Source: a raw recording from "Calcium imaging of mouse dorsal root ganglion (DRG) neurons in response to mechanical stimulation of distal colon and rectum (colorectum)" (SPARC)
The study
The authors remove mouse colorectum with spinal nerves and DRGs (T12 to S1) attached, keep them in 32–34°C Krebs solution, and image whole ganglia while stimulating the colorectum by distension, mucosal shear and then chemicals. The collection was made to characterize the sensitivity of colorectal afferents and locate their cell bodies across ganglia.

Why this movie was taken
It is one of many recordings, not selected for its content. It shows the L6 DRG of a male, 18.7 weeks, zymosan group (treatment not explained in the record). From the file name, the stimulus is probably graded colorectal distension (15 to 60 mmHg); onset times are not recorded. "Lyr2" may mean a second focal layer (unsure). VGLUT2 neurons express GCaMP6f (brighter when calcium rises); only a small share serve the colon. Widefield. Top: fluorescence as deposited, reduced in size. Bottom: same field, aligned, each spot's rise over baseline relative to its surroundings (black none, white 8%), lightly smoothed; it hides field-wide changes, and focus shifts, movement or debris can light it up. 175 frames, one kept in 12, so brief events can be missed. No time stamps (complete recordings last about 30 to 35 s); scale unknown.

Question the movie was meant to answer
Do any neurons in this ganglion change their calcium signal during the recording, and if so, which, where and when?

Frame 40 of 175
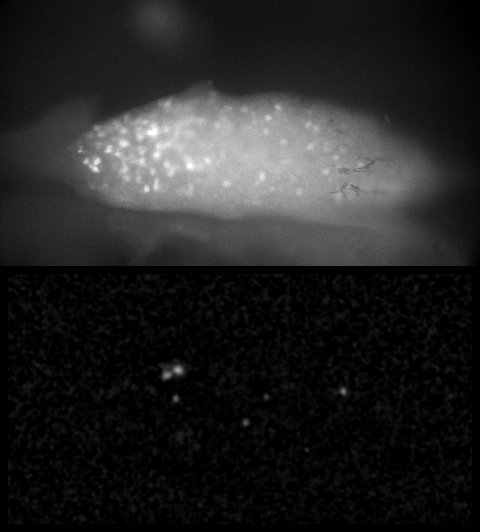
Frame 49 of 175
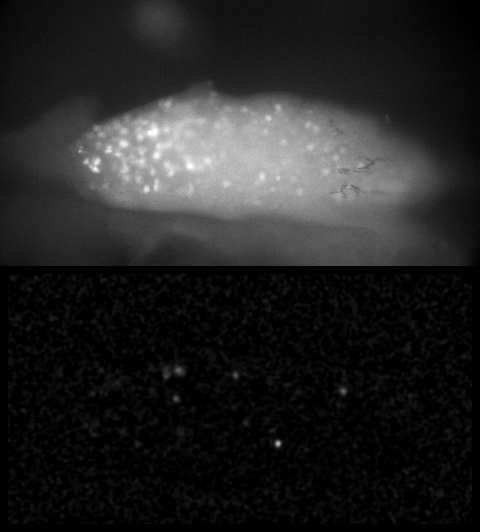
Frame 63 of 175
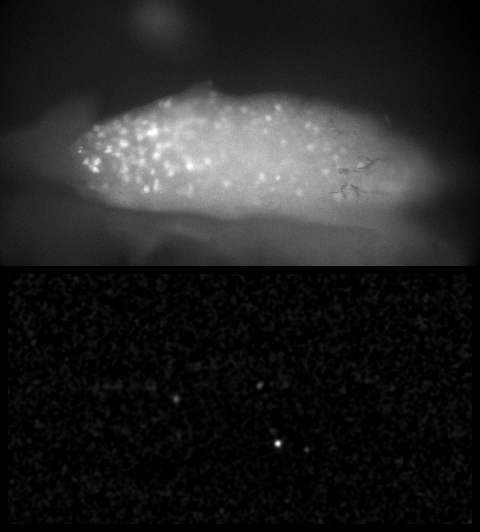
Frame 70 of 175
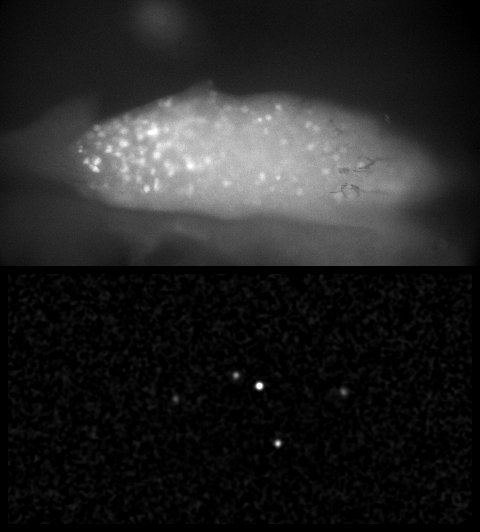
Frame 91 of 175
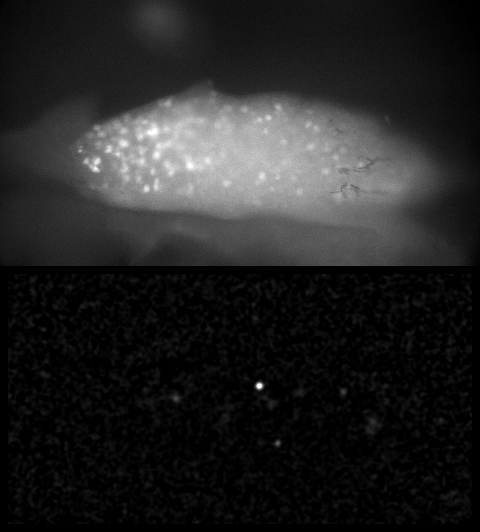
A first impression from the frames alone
Two distant neurons turn on together four times at a fixed 32-frame spacing, probably tracking four distension steps. Seen: joint onsets near frames 36, 68, 100 and 132, each with an abrupt shift of the whole ganglion, and further shifts near 61, 93, 124 and 157. Inference: steps of about 25 frames with gaps of about 7, so these are the best candidates for colonic afferents. They also adapt differently: the mid-ganglion cell fires briefly at onset, while the sparse-end cell holds a plateau in the first two steps and loses it near release. That resembles dynamic and sustained mechanoreceptor coding side by side. Movement at the same moments is the main confound, mostly for the weaker sparse-end cell.

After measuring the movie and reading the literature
Two gut-sensing neurons follow four colon-stretch steps
In one mouse ganglion, two sensory neurons far apart brighten at four evenly spaced moments that probably are four steps of colon stretching, but the brief-versus-sustained difference between them is not a fixed property, because the spot that answers briefly here stays bright through every step in a second recording.

No pressure log, run order or focal position is available, so pressures and causes below are inferred; what is seen is timing and brightness in one ganglion of one mouse.

Two of two named somata respond at four of four onsets 32 frames apart (36, 68, 100, 132). The sparse-end soma steps up and falls back near 61, 93 and 157; the mid-ganglion soma gives brief events. With a second distension recording of the same ganglion, Lyr1_2d, 15 of 16 soma-step pairs respond; the exception is the sparse-end cell in step 1. Given any period from 20 to 45 frames, the sparse-end cell here and the mid cell in Lyr1_2d choose 32, and the sparse-end cell there ties at 31-32; neither cell chooses 32 under mucosal shear. No circular shift of 174 reproduces either cell's alignment here, though a stricter mid-cell score was matched by 2 of 173.

Processing does not explain this. I used the deposited panel, not the enhanced one or a projection. Moving a quiet image by the measured shifts yields at most 0.34%, plausible blur at most 0.41%, and 82 bright and 40 dark landmarks at most 0.75, against 3.56 and 2.39 for the cells. Keeping one frame in 12 can hide short events but cannot create plateaus. The weak points: sparse-end steps 3-4 are only about 2%, near pigment, with a simultaneous sharpness loss; mid step 4 fails a 3-SD single-frame test; mid also fires off-onset at 49 and 53 and leads by 2-3 frames at 66.

Protocol timing fits: published steps are 5 s at 15, 30, 45 and 60 mmHg, and 25 frames is 5.0 s at 60 frames/s (6.0 s at the paper's 50).

The coding interpretation does not hold. In Lyr1_2d the spot at the mid position, centred within about 0.15 pixel, stays above half-peak for 20-24 of 25 frames per step, against 6, 5, 3 and 1 here. The sparse-end cell differs the other way in step 1: 0.7% there, 4.3% here. Behaviour thus varies between runs, unless two stacked neurons are seen in the two layers (about 20%); the layer label does track the mid cell's behaviour. Simultaneous two-camera recording is unlikely, since the same cells correlate at most 0.34 and large signals are unmatched.

Neurons responding to distension and shear are the authors' muscular-mucosal class, 18.4% in L6 (PMC6513768), so the main finding is ordinary. The nearest paper opened is PMC7991386. What remains as a lead is the opposite run-to-run change in two cells, mechanism untested.

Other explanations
1. Motion or focus artefact (mid <2%; sparse steps 1-2 about 3%; sparse steps 3-4 about 12%). For: tissue shifts and sharpness losses coincide with steps; pigment edges mimic steps late. Against: simulated motion at most 0.34%, simulated blur at most 0.41%; 82 bright and 40 dark landmarks at most 0.75; mid events at 49 and 53 have no rigid jump. The blur model is uniform and does not cover out-of-plane tilt or a cell entering the layer.

2. Mid is spontaneously active and coincides by chance (about 5%). For: off-onset events at 49 and 53, early event at 66, events before shear onset, bumps before step 1 in Lyr1_2d. Against: 0 of 174 shifts (2 of 173 on the stricter score); full plateaus in 4 of 4 Lyr1_2d steps.

3. Two stacked neurons at the mid position, one per focal layer (about 20%). For: brief in 2 of 2 Lyr2 movies, sustained in 2 of 2 Lyr1 movies, so behaviour tracks layer. Against: footprint centres agree within about 0.15 px, width nearly equal (1.94-2.08), both layers show the same surrounding somata. Not resolvable without a focal stack.

4. Lyr1 and Lyr2 are one simultaneous two-camera recording (the paper's rig can do this), so not a repeat (about 5%). For: onsets differ by a near-constant 3-6 frames; c271 correlates 0.54 at lag 4. Against: mid correlates 0.31 at best, sparse 0.34; cells with 14-18% signals in Lyr2_2d are 1-4% in Lyr1_2d at the same place.

5. True fixed phasic and tonic types (about 10%). Needs rival 3.

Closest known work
Nearest: PMC7991386 (opened; the source). Same preparation, step protocol, response classes and movement during distension. Differs: classes rest on threshold and shear; the parts read do not compare phasic with sustained responses or repeat runs.

PMC6513768 (opened): 791 lumbosacral colorectal afferents, 90.8% in L6, 18.4% muscular-mucosal in L6; same 5-s steps; Fig. 3B,C captions show distension and shear traces; single spikes resolved up to 4 Hz. Differs: population topology; no run-to-run change of a cell in the parts read.

PMC3791392 (search abstract only): stretch-activated firing imaged at colon afferent endings.

PMC5117853 (search abstract only): inflammatory soup changes cutaneous afferent responsiveness, more losing than gaining; different tissue, applied agent.

Left as new: only the opposite run-to-run change of 2 cells in 1 ganglion, cause untested.

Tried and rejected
- Motion, focus, bright- and dark-landmark explanations: rejected for mid and for sparse steps 1-2; sparse steps 3-4 remain weaker.
- Fitting sustained boxes to mid in this movie: poor (R2 0.33, wrong phase).
- Narrow period search (26-38) over all active spots: many pigment edges and slow cells fit at its limits, so discarded; replaced by 20-45 for the two cells.
- In Lyr1_2d circular shifts reached the score in 4 (mid) and 3 (sparse) of 174, mostly shifts by 1-5 frames, i.e. the same alignment.
- S1_2d and T13: S1 and T13 fits mostly hit the start limit of 60; inconclusive.
- Large slow cells (259,120), (278,177), (246,157): not locked to the four steps; (178,104) follows loosely with declining responses, not pursued.
- First registration script failed on an argument.
- Literature searches for phasic/tonic or run-to-run switching of colorectal DRG neurons: no match.

